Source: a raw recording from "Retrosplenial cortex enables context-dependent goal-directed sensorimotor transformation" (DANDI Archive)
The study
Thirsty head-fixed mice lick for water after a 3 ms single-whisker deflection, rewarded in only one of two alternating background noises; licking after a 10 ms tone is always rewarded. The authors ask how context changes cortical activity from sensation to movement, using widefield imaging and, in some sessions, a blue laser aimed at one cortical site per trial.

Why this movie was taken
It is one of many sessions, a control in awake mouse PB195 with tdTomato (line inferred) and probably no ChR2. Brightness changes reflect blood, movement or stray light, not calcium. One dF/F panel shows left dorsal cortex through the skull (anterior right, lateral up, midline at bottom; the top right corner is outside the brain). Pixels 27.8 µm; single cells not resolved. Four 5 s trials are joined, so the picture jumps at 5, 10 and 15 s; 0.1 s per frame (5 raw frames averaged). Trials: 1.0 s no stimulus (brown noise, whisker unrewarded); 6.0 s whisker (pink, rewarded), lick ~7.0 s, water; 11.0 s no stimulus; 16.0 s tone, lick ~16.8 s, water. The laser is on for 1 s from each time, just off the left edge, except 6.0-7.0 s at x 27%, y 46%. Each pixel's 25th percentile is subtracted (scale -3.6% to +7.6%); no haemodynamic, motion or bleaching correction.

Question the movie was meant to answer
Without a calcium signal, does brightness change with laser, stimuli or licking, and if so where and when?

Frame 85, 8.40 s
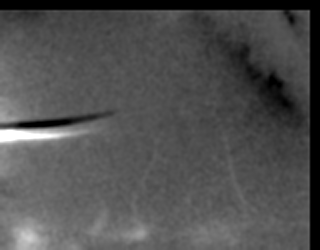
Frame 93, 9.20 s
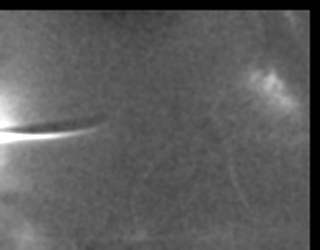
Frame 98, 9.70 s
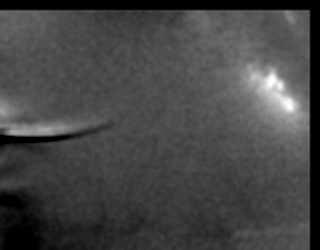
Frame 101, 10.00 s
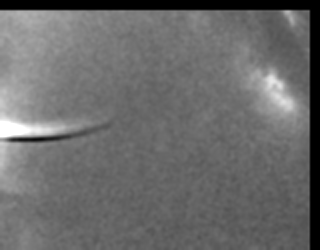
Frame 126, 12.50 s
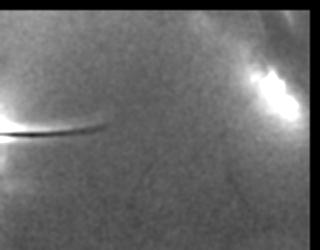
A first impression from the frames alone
The movement-related light sequence after the two rewarded licks looks similar when aligned to the lick. Seen in the frames and notes: the border patch nearly clears 0.3-0.4 s after the lick (7.3 and 17.2 s) and is strongly dark again at 0.5-0.6 s (by 7.5 and 17.4 s). The posterior edge is bright at 1.5-1.6 s (8.5 and 18.4 s). By 2.5-2.6 s the hair lies medially with a dark posterior edge and a bright patch (9.6 and 19.3 s). The earlier flip follows stimulus onset. This suggests one movement programme that begins with the stimulus and continues relative to licking or water, perhaps as drinking, swallowing and a return to posture. The match is imperfect: darkness covers the hair's base at +0.7 s in one trial and +0.2 s in the other, the posterior edge is also bright at other times, and the matches were chosen after viewing. In a calcium recording, such a lick-aligned artefact would survive trial averaging and resemble reward or licking activity.

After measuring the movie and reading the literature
A brief border rebound follows the first lick
In two mice whose brain label cannot report calcium, the edge of the brain image darkened after the cue in all six rewarded lick trials and briefly rebounded 0.2-0.4 s after the first lick, probably because the animal moved, but the longer sequence described after the lick did not repeat.

Two tests this claim needs could not be run: face or body video with full lick times, and lick without water. Cause is therefore untested.

The mouse carries a label that cannot report calcium, so these changes are not neural activity. The listed events exist in the main movie: after each stimulus the front-lateral border darkens within 0.1 s, clears briefly at 7.3 and 17.2 s, darkens again, and later the posterior edge brightens. Two trials whose licks differ by 0.2 s cannot decide the alignment: the posterior edge fits the stimulus better, the midline the lick, and the patch neither.

Six hits in two mice help more. The border patch is clipped at black, so I averaged border-side pixels that stay above the floor. In all 6 of 6 hits they rebound 0.2-0.4 s after first lick. Peak times scatter by 0.08 s around the lick and 0.19 s around the stimulus; shuffling reaction times gives p = 0.017, the smallest possible with six trials. This corrects my earlier draft, which read a clipped trace as no rebound. The test was chosen after seeing traces, later bumps can be as large, one of seven pixel selections fails the timing test, and the two mice differ in delay. Threshold measures of clearing and midline offset favour neither alignment, with little power.

The rest of the sequence is weaker. The clear-then-dark rule in the patch holds in 2 of 6 hits, both the original ones. Posterior brightness at lick +1.5-1.6 s is unremarkable in the other four hits. Hair position could not be tested elsewhere.

The onset is separate. It appears in 6 of 6 hits and in one tone trial without a detected lick, which has no comparable rebound and recovers in about 1.8 s. Five whisker misses lack the prompt darkening, so the stimulus alone is not enough; response or engagement seems required. One no-lick trial is thin evidence, and a failed lick could have been missed.

Laser offset and blood fit poorly. The likeliest account is movement: a change after the stimulus, then a short rebound around first licking or water. Licking and chewing are already named as drivers of brain movement, and sounds evoke fast stereotyped movements. The paper passages read show stimulus-aligned controls and no mention of this. For calcium recordings, a small lick-locked contaminant near the border is plausible; a 2.6 s programme is not shown.

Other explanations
1. Whole sequence is one programme locked to lick or water through 2.6 s (the reader's reading), about 10%. For: main pair. Against: full patch rule 2 of 6; posterior edge not lick-locked and better at stimulus lag in the main pair.

2. Stimulus-launched movement only, the rebound being chance or set by time from stimulus, about 20%. For: onset without a lick; later bumps reach 0.33; post hoc choice. Against: 6 of 6 rebounds and p 0.017 in two related tests.

3. Laser offset at stimulus +1.0 s, about 3%. Against: rebound peaks fall at offset +0.3, +0.2, -0.1, 0, 0, -0.2 s (laser timing uncertain for the -0.1 trial), and offset in no-stimulus trials leaves the border near 5% with a brief dip to 4.3%.

4. Blood volume, under 5% for the border. Against: several percent within 0.1 s; haemodynamics are slower (established knowledge). The slow fall in the centre may be blood.

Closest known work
Nearest: PMC12119086 (opened, passages). Same idea: calcium-insensitive label changes with behaviour, and licking and chewing are named as strong drivers of brain movement. Differs: mainly two-photon GFP and haemodynamics; no post-lick border rebound in the passages read.

PMC8285666 (opened, passages): similar whisker-to-lick task with tdTomato widefield controls; smaller task-related signals, some positive at midline and front. Differs: assigned to intrinsic signals; no such rebound in the passages read.

PMC9905016 (opened, passages): sounds evoke stereotyped movements, some within 50 ms; fits the onset. PMC13326863 (opened, passages): tones trigger whisking and body twitches. PMC13313688 (source, opened in part): same dataset. PMC7318612 (abstract only): behaviour-related z-motion.

Left as new: only the timing and place of the brief rebound in this preparation.

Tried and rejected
My first draft called the late events unrelated to the lick. Its 'no clearing' in the rec_16214276 hit came from the clipped patch; unclipped pixels show a rebound there, so that claim is withdrawn.
Lag scans of raw and differenced traces in the main pair and shift nulls: inconclusive.
Hair position by darkest/brightest row: jumps between edges; coarse use only.
Laser offset: not supported. The a check laser check used a doubly scaled array and was redone in a check.
Five-hit patch peak test: p 0.050.

Could processing make it? Subtracting each pixel's 25th percentile shifts levels, not timing; 0.1 s averaging blurs individual licks; 8-bit clipping hides depth and hid one rebound; joined trials do not matter within a trial. Excerpts were chosen from long sessions, so frequency is unknown. Projection does not apply.

